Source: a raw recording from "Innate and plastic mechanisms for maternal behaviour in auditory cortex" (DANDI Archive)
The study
The authors image calcium in excitatory or inhibitory neurons of the auditory cortex of female mice while playing tones, recorded pup distress calls, or calls morphed to be faster or slower. They ask how much of the cortex's sensitivity to pup calls is innate and how experience with pups and oxytocin shape it.

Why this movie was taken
It is one of many recordings. NV103 is a pup-naive virgin C57BL/6 female, never co-housed with pups, imaged on three consecutive days as a control for hearing calls under the microscope; this is day 1. Calls with altered inter-syllable intervals were played. The session label names call 71b, listed as a prototype; the label's numbers are not explained and sound times are not stored. One grey panel shows in vivo two-photon imaging of a calcium indicator (type not recorded) in excitatory neurons; brighter means more calcium. The clip is raw frames 325-558 of 2020, about 0.26 s apart, lasting 58 s. A 7-frame (1.8 s) running mean and spatial smoothing blur brief events; fine grain is photon noise. Contrast is fixed; motion and bleaching are uncorrected. Scale is unknown and orientation may be altered.

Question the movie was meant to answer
Do excitatory neurons in a pup-naive female change in brightness while tempo-morphed calls are played, and if so which cells and when?

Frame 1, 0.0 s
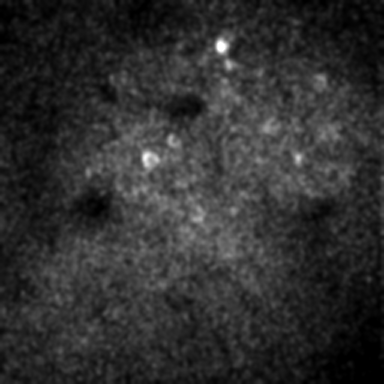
Excitatory neurons of the auditory cortex sit here in a felt of their own dendrites and axons, and the calcium indicator inside them reports firing indirectly. Spikes open voltage-gated calcium channels, calcium binds the indicator, and brightness rises quickly, then decays over roughly a second or more as pumps clear the calcium. Thalamic and cortical inputs carry sound to these cells while local inhibition usually keeps their firing sparse. The experiment asks whether calls with altered syllable timing drive any of them in a female without pup experience.

At this moment most neurons appear quiet: few somata stand out from a diffuse neuropil glow. Two neighbouring cells left of centre show bright rings around dimmer middles, as expected when indicator fills the cytoplasm but stays out of the nucleus. A fainter ring lies below them, and a few dim cells lie to the right. The compact, brightest body near the top looks filled; it could be an active cell, one with high resting calcium or heavy expression, or a soma cut off-centre. The dark, signal-free patches are probably blood vessels. One frame cannot separate activity from expression, so these brightnesses serve only as a baseline, and sound times are unknown.

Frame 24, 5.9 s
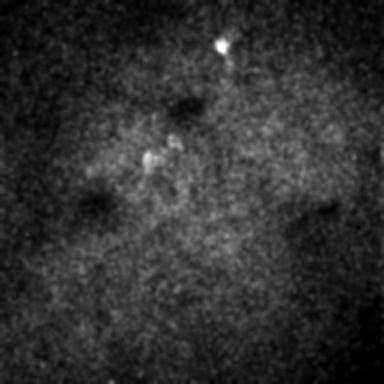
No neuron shows a convincing calcium rise over these six seconds; the tissue has more likely shifted slightly in depth, so the focal plane now cuts the same cells differently. The brighter ringed neuron left of centre becomes a lopsided wedge and is dimmer by the end, while its upper neighbour fades and then returns with a different outline. Falling calcium alone should dim a soma without reshaping it. The dark vessel-like patches change shape too, which calcium cannot explain, and breathing or small body movements probably move the brain this way.

The small bright cell on the right fades within about a second, and the faint ring below centre is lost by about two. Either could be calcium clearing after earlier spikes, but loss of focus fits equally well. The brightest body stays bright throughout, which weakens the idea of one brief transient and favours strong expression, high resting calcium or sustained firing. No response to calls can be claimed here.

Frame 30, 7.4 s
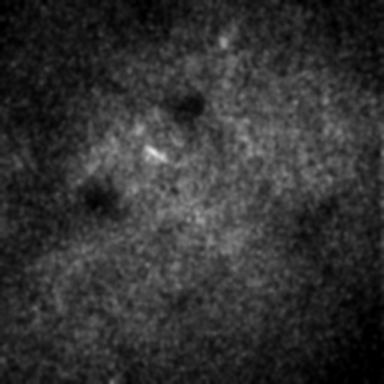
The plane of tissue being imaged probably moves again here, and this explains the changes better than a burst of firing. Over about a second and a half, the left-of-centre neuron briefly regains a ring-like outline, then gives way to a narrow, brighter oblique bar. Calcium entry would brighten a soma within its existing outline; this change of form suggests that the optical section has moved to the cell's edge, a thick proximal dendrite or a neighbouring process. Extra calcium in that structure remains possible.

The brightest body near the top fades steadily over the same interval, and the left-of-centre cell's upper neighbour nearly disappears. Calcium clearance after firing could produce such a fade, but the nearby vessel-like gap becomes rounder and the right-hand one less distinct at the same time, favouring a shared depth shift. The top body's earlier steadiness therefore says little about its firing. Neither the bar nor the fading cells can be counted as call responses.

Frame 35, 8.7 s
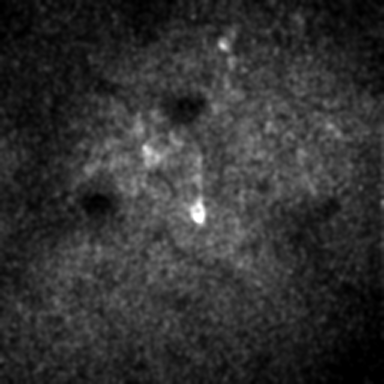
One excitatory neuron just below centre now gives the strongest candidate for firing so far. Its soma emerges from the neuropil within about half a second and keeps brightening in nearly the same place and outline, becoming the brightest cell in view. A thin process running from one pole toward the nearest vessel-like gap appears with it, probably a dendrite. Spikes that invade a dendrite as well as the soma would load both with calcium, and a small dimmer spot in the soma may be its indicator-free nucleus. The 1.8 s averaging would turn even an abrupt rise into this steady ramp.

Depth movement still competes as an explanation: over the same second the oblique bar broadens back into a wedge, the top body regains brightness, and the vessel-like gaps change shape. The plane may simply have reached this cell, or both may be happening. Decay while its neighbours hold their shape would favour calcium. With sound times unknown, even real firing could not be assigned to a call.

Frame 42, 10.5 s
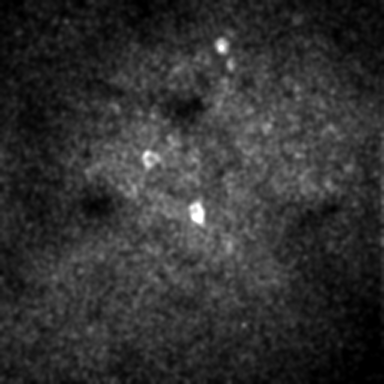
The neuron below centre probably still holds raised calcium, and firing is now a stronger explanation for it. Its soma stays the brightest in view for nearly two seconds and looks slightly broader before its dim spot, perhaps the nucleus, shows more clearly again near the end. Repeated spikes or slow clearance could sustain this, though display saturation may hide a rise or fall.

Meanwhile the left-of-centre neuron regains a compact ring around a dark middle and the top body becomes rounder and brighter, so the plane has probably moved back toward its starting depth. There, only a faint ring lay below centre; if that was this cell, focus alone poorly explains its present brightness. The match is imperfect, because the left cell's upper neighbour has not regained its ring.

The presumed dendrite fades along its length after about 9.2 s while the soma stays bright. Thin dendrites can clear calcium faster than somata, but the process may simply have left the plane.

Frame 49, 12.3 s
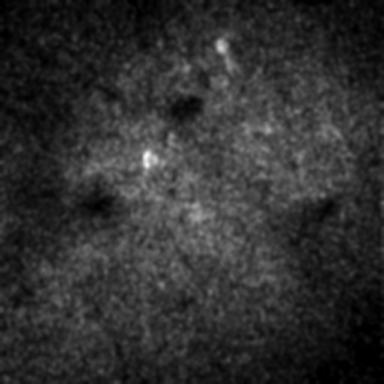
The neuron below centre loses its bright signal, as expected if firing has stopped and its calcium is being pumped out or sequestered. Its soma dims from about 10.8 s, and as it does so the dark centre, probably the nucleus, shows more clearly within the same outline. By about 12 s only a faint patch remains against the neuropil. The left-of-centre neuron stays bright and keeps most of its ring until then, so the loss is not shared by all cells. That partly meets the test set earlier and strengthens the case for a calcium transient.

Depth movement is not excluded. Toward the end the top body dims and a thin process, probably a dendrite, joins it, while the vessel-like gaps sharpen. Because the fade lasts about as long as the averaging window, an abrupt slip out of focus could look the same, and the ramp cannot give a clearance rate. This remains a candidate event in one cell, with no known link to a call.

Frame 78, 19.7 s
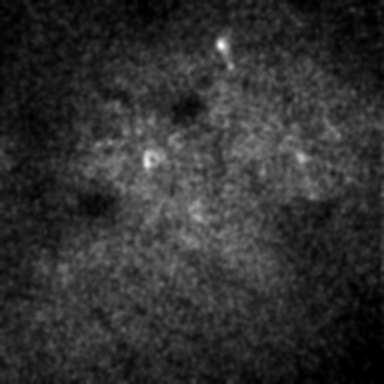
No excitatory neuron gives a second clear calcium rise over these seven seconds; drifting depth again explains most of the change. The left-of-centre neuron stays bright, but from about 13 s, and on and off until about 18 s, a thin process, probably a dendrite, extends from its lower pole, then fades as the soma opens into a wider ring. Its upper neighbour briefly brightens near 14.8 s as a small filled body. A short burst could do this, but the top body brightens and sharpens at about the same time, so focus fits as well.

The neuron below centre holds a low, steady level until about 13.8 s, is lost between about 15 and 17 s, and returns near 18.2 s to the same low level, about a third of its peak near 10 s. That recurring level is probably its resting signal when in focus, which supports calcium as the source of its earlier brightness. By 19.7 s it is fading again, the upper neighbour shows a faint ring, and a compact cell is brightening on the right. This resembles the opening view, though the top body's attached process shows the match is imperfect.

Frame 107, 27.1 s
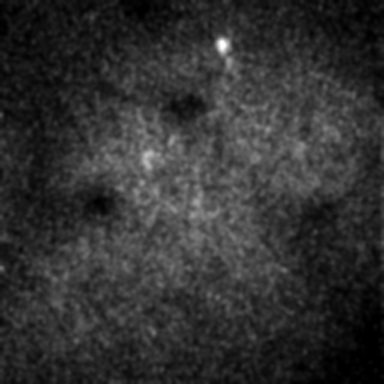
The right-hand cell gives this interval's clearest change, a weak candidate for firing in a second neuron. It had begun to brighten by 19.7 s, peaks near 21 s with a thin tapering process, probably a dendrite, stays bright to about 22.5 s, then sinks back to a low level by about 24.6 s. Spikes loading the soma and its dendrite could do this, and the left-of-centre neuron keeps its ring over the same seconds. Focus competes, because this cell was almost as bright at the start without a burst being seen, and the upper neighbour's ring comes and goes near 21 s too.

Elsewhere slow drift through the focal plane fits best. The left-of-centre neuron becomes a lopsided wedge with a tail, probably a proximal dendrite, by 23.6 s, and has opened into a ring again by about 25 s. Calcium changes alone would not reshape a soma this way. By 27.1 s it has dimmed to a broken ring while the top body stays bright; falling calcium may contribute, though the lost outline points to focus. The top body's filled brightness probably reflects heavy expression or high resting calcium rather than responses to calls. No call can be linked to any of these changes.

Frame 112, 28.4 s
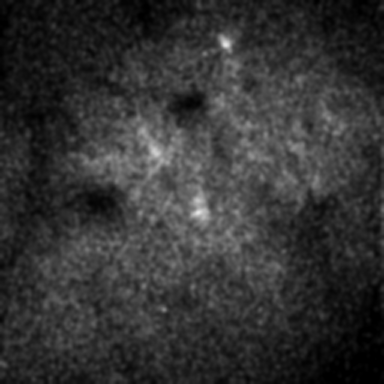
The neuron below centre brightens again, but the plane of focus is clearly moving at the same time, so this second rise is ambiguous. Its soma starts to emerge at about 27.4 s and gains brightness over the next half second or so, tapering into a short process, probably the base of a dendrite, toward the upper vessel-like gap. New spikes would load soma and proximal dendrite with calcium this way.

Over the same second, however, the left-of-centre neuron's broken ring dissolves and an oblique bar with fine branches appears close by, probably a dendrite, while the top body dims and becomes oblique. A similar bar and a fading top body came just before this cell's first rise near 8.7 s. That repetition weakens the earlier case for firing: the cell may simply come into focus at this depth. Movement and firing could also coincide, for instance during a change in arousal, but nothing here tests that or links the rise to a call.

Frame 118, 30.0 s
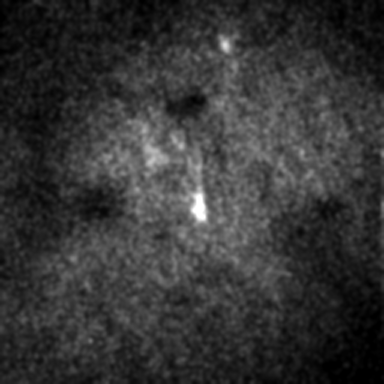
The neuron below centre probably fires here, but the tissue moves more than at any earlier time, so this candidate is less secure than its size suggests. Its soma brightens steeply until about 29.2 s, moving with the tissue and hiding the dim spot that may be its nucleus, then stays at or near display saturation to 30.0 s. A process toward the upper vessel-like gap brightens with it and can be followed further from the soma, looking broader or split by the end. This is probably the apical dendrite, loaded by spikes travelling back from the soma. Such spikes spread in milliseconds, so its slow emergence reflects averaging, calcium build-up or a shifting plane, not visible propagation.

The surrounding neuropil also brightens, by up to about 18% around the left-of-centre neuron and 9% elsewhere, and the whole field slides sideways by about a quarter of a soma's width. Axons and dendrites may be loading with calcium together, perhaps during arousal or a body movement, or the plane may have reached brighter neuropil. The left-of-centre bar thickens into a wedge and the top body dims and partly recovers, much as around 8.7 s, so this depth may simply expose a bright cell. No call can be linked.

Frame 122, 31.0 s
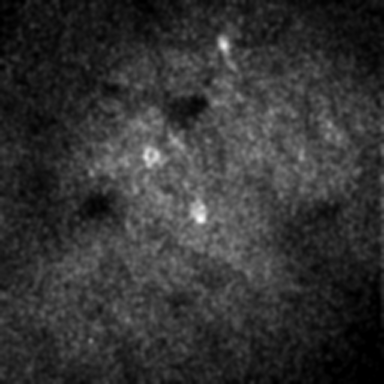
The neuron below centre is losing signal as the focal plane shifts, so calcium clearance and focus are mixed here. Its soma is still at or near saturation at 30.2 s, then dims quickly, and uneven brightness within it becomes visible. The presumed apical dendrite fades faster and is almost gone by 30.7 s. Thin dendrites, with more membrane per volume, often clear calcium sooner than somata, but this one may simply have left the plane.

Over the same second the left-of-centre wedge closes into a compact ring around a dark, probably nuclear, centre. The top body regains its attached process, and the upper vessel-like gap enlarges. Much the same order followed the first event, around 9 to 10.5 s.

At 19.7 s, in a broadly similar view, this cell was only a dim ring. Its greater brightness now favours leftover calcium from firing, although averaging carries some earlier signal forward. Whether it dims further while the left ring holds will be the better test.

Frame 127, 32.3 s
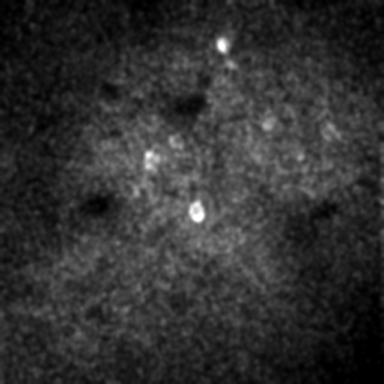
The neuron below centre probably still carries raised calcium, and this moment separates calcium from focus better than any before. After its dip it brightens again from about 31.5 s, first at its lower pole, and by 32.3 s it is a crisp, near-saturated ring around a dim, probably nuclear, middle. Meanwhile the upper neighbour regains a faint ring, the top body brightens and the neuropil settles back, so the plane is probably nearing the depth seen at the start and around 14.5 s. There this cell was a dim ring or barely visible, so depth alone poorly explains its brightness now.

New spikes could cause the rise, or the plane may be recutting a soma still loaded from its earlier burst. The test set at 31.0 s failed, because the left-of-centre ring collapses into an uneven bracket, which also makes the depth match imperfect. A compact body also emerges on the right. It is not the cell that brightened near 21 s but lies nearer the midline of the field, where only a dim patch showed at the start; focus or weak firing could reveal it. No call can be linked.

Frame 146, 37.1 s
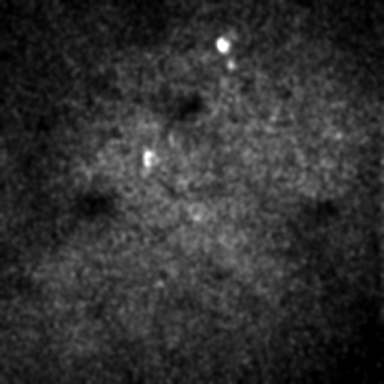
The neuron below centre is probably clearing calcium after a burst, and this is the best evidence so far that it fired. Its soma peaks near 33.0 s, when its dim nucleus is almost hidden, then dims over about four seconds. It keeps the same place and ring-like outline until only a faint ring is left, at the low level it showed near 12-13 and 18-19 s. Pumps and internal stores removing calcium would lower cytoplasmic brightness this way, and the fade outlasts the averaging window. Between 33.8 and 35.6 s the left-of-centre neuron holds a clear ring and the top body stays bright, so the test set at 31.0 s is now met, and shared focus loss or bleaching explains the fade poorly.

The compact body that had just emerged on the right peaks near 33.5 s, about three times brighter than at 31.2 s, and is back at its former level by 34.8 s. It is a second candidate for brief firing, since around 14.5 s, with similar outlines in the left and top cells, it stayed weak; a local shift in depth is not excluded. The plane does still move: the left ring narrows to a wedge by 37.1 s, and the upper neighbour shrinks to a short streak. No call can be linked.

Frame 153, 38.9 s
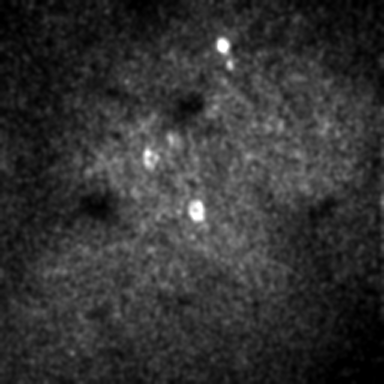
The neuron below centre probably fires again, rising this time from a soma already in view. It holds a faint ring until about 37.5 s, then brightens steeply within the same outline to near saturation by 38.9 s, with a small dim spot, probably the nucleus, still visible. Spikes opening calcium channels would fill the cytoplasm this way, and the averaging makes the true onset look slower than it was.

Unlike the rises near 8.7 and 28.4 s, this one comes with no oblique bar by the left-of-centre neuron, no fading of the top body, no sideways slide of the tissue and only a slight rise in the neuropil. The worry that the cell brightens only when the plane reaches that depth is therefore weaker. Its presumed apical dendrite does not clearly appear, probably because it lies outside this plane.

Some drift in depth remains: the left wedge opens slightly toward a ring, the spot beside the top body brightens, and the upper neighbour's streak becomes a small, clearly brighter body. Focus could add to the rise, but these changes are smaller than the roughly threefold gain below centre. One cell firing repeatedly against quiet neuropil fits the sparse activity described in awake rat auditory cortex [PMC2214813], spontaneous or call-driven.

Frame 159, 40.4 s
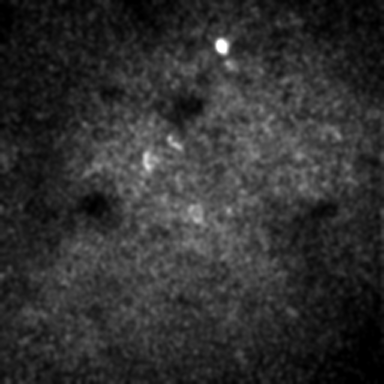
The neuron below centre probably returns toward rest after a short burst, with calcium being pumped out of its cytoplasm. Its soma is still near saturation at 39.2 s and bright at 39.7 s, then dims within about a second, first showing its dim centre, probably the nucleus, and ending as a faint ring in the same place and outline. The top body stays bright, so the loss is not general.

This fall is several times faster than the four-second fade after 33 s. Clearance in one cell should not change that much, so either a few spikes kept calcium raised through the earlier fade, or a shift in depth helps remove the signal now. Rise and fall together last little longer than the averaging window, so the true decay cannot be read.

Focus does move: the left-of-centre ring narrows to a crescent, its upper neighbour becomes an oblique streak, and the spot beside the top body fades. A similar wedge and streak accompanied this cell's faint state at 37.1 s, so a brief shift in depth could contribute to both the rise and the fall. No call can be linked.

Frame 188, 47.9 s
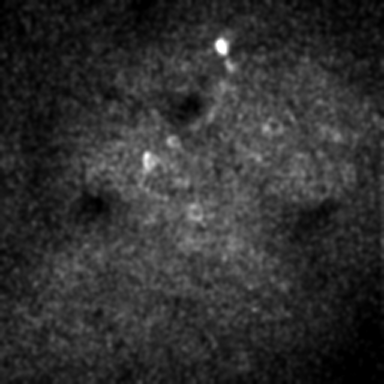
No excitatory neuron shows a convincing burst here, and the neuron below centre appears to be near its resting calcium level. It is lost by 41.7 s, shows only as a faint patch around 44-45 s, sinks again near 46 s, then returns by 47.9 s as a dim ring around a probable nucleus, at about the level it showed at 12-13, 18-19 and 37 s. Drift in depth therefore takes this cell between invisible and dim without the near-saturated brightness seen earlier. That supports calcium as the source of those peaks, although the plane with the oblique bar is not revisited here.

The left-of-centre neuron fills from a crescent into a wedge, and from about 45.3 s a thin curved process, probably a dendrite, extends from its lower pole. A similar process appeared around 13-18 s, partly while the cell below centre was lost, so the tissue is probably retracing the same depths. The upper neighbour is a small rounded body at 44.8 s, fades, and returns by 47.9 s, in step with the top body, as a shared movement would produce. A faint ring also opens on the right at 47.9 s, where the compact body peaked near 33.5 s; it is probably the same cell cut through its middle, now with little calcium.

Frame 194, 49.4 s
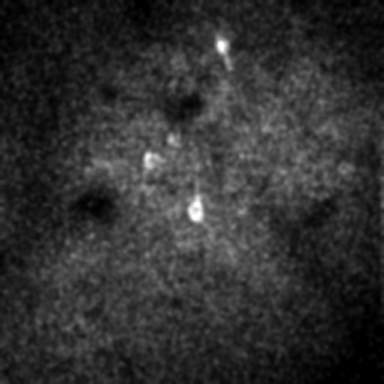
The neuron below centre probably fires another burst, loading its soma and the base of its apical dendrite with calcium. It was already a focused dim ring at 47.9 s. The ring brightens slightly by 48.4 s, then steeply to near saturation by 49.4 s, while its dim centre, probably the nucleus, stays visible. Because the ring was in view before the rise, the plane simply reaching a hidden bright cell is a poor explanation. The soma also tapers into a thin process toward the upper vessel-like gap, where the presumed apical dendrite appeared in earlier events.

Depth still shifts over the same second: the right-hand ring dissolves, the curved process below the left-of-centre neuron fades, and the top body dims as its attached spot becomes a continuous stalk. The stalk-like dendrite may therefore owe its visibility partly to focus. The repeated pairing of rises with movement could reflect arousal, but this is a guess, and no call can be linked.

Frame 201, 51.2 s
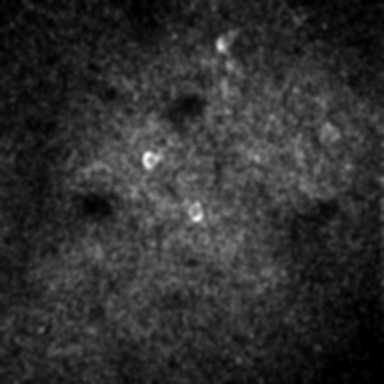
The neuron below centre probably stops firing and clears its calcium. Its soma stays near saturation until about 50.2 s, with its dim, probably nuclear, centre almost hidden at the peak, then dims over about a second to a moderate ring in the same place. Its tapered dendrite base disappears by about 50.9 s, through clearance or loss of focus. The whole bright phase lasts little longer than the averaging window, so the true burst could have been very brief, and the plateau need not mean sustained spiking.

Focus shifts at the same time: the left-of-centre bracket closes into a crisp ring, its upper neighbour fades, the top body dims and its stalk breaks into spots, and a different faint cell emerges far to the right. The left neuron's sharpening shows that the loss is not general, but a similar closing followed the events near 9 and 30 s, so depth may add to the dimming. No call can be linked.

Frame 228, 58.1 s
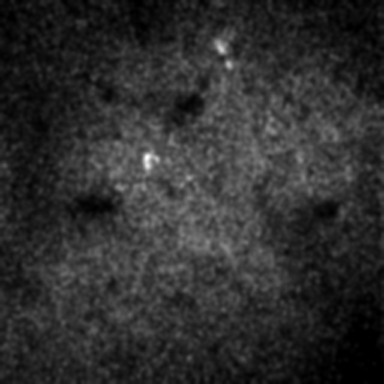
The neuron below centre disappears within about a second and stays lost to the end, so it gives no further sign of firing. At rest it has shown as a dim ring when in focus, so calcium clearance alone should not erase it; the plane has probably left the soma. The left-of-centre neuron keeps its ring at 52.2 s but grows a thin lower process, probably a dendrite, as it did around 13-18 and 45 s when the other cell was also dim or lost. The same movement may have added to the dimming near 51 s.

The left neuron then fills into a bright wedge by 54.8 s and opens into a hook by 58.1 s. A weak burst is possible, but the reshaping favours focus. The far-right cell fades too. The top body stays well below its brightness at 48 s: it is at less than half by 52 s, partly recovers near 55 s and dims again by the end. Background neuropil does not decline with it, so bleaching is unlikely and the plane probably cuts the body's edge.

Overall, one excitatory neuron probably fired repeatedly, with peaks near 9-10, 29-33, 39 and 50 s, and two cells to the right gave weaker candidates near 21 and 33.5 s. Without sound times, these could be spontaneous or call-driven.

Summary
Excitatory neurons in auditory cortex report firing here indirectly: spikes admit calcium, the indicator brightens, and clearance dims it over about a second or more. Most cells looked quiet for the whole 58 s. The neuropil brightened together once, by about 9-18%, around 27.5-31 s while the tissue slid sideways, so shared activity and movement cannot be separated there.

One neuron below centre was the exception. When in focus at rest it was a dim ring (12-13, 18-19, 37, 47.9 s), but it rose to about three times that level, at or near display saturation, at about 9-10, 29-33, 39 and 50 s. A process toward the upper vessel-like gap, probably its apical dendrite, appeared in the first, second and last events. The four-second fade after 33 s, while the left-of-centre neuron held its ring until about 35.6 s, is the best evidence for calcium clearance.

The tissue also drifted through the focal plane, reshaping the left-of-centre neuron between ring, wedge and bar and hiding or revealing others. The top body, though usually bright, fell to about a quarter of its brightness near 7 s, to a third near 29 s, and to less than half after 51 s.

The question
The movie answers partly. At least one excitatory neuron in this pup-naive female probably changed its calcium: the cell below centre, with peaks near 9-10, 29-33, 39 and 50 s. Frames at 33.0-37.1 s (fade in place) and 47.9-49.4 s (a visible dim ring brightening) show it best; 40.4 s shows its dim state. The rise at 28-30 s is the least secure, because no other time shows a clearly matching view. In another 58 s recording of the same field that day, with similar neighbours drifting in and out, this cell never reached half these peaks, so drift alone seldom makes it bright. Two cells to the right gave weaker candidates, near 20-22.5 s and 33.5 s. Other changes cannot be separated from depth movement, and weak responses could be hidden by averaging. Whether any change was driven by calls, or depended on their tempo, is not answered: sound times are missing, and one clip offers no comparison between tempos or with silence.

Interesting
1. The active neuron's main bright episodes began near 8, 28, 38 and 48.5 s, roughly multiples of ten seconds apart; near 18 s it only returned to its dim ring. This could reflect regularly timed sounds answered unreliably, a slow cortical rhythm, or chance. Confidence is low: there are few events, the second had two peaks, and no ten-second rhythm was evident across cells in this clip or five others from the dataset. Aligning all 2020 frames to the sound log, with silent trials, would test it.

2. Several rises coincided with depth shifts, most strongly at 28-30 s, when neuropil also brightened. Arousal or movement could drive both, or focus could exaggerate the calcium signal; in awake mice, shifts of several microns in depth are known to change brightness and to distort apparent links to running [PMC7318612]. That they coincide is fairly clear; the cause is not. Recording pupil and running, and adding a calcium-insensitive structural label, would separate these.

3. The top body usually looks filled, lacks a visible nucleus, and has a small bead beside it from the first frame that at times (12.3, 19.7, 49.4 s) joins it as a stalk. It may be an off-centre soma with a dendrite passing through the plane, a thick dendrite cut across, or an overexpressing cell with indicator in its nucleus, as long-term expression can produce [PMC9699699]. Confidence is low. A z-stack with a nuclear marker would identify it.

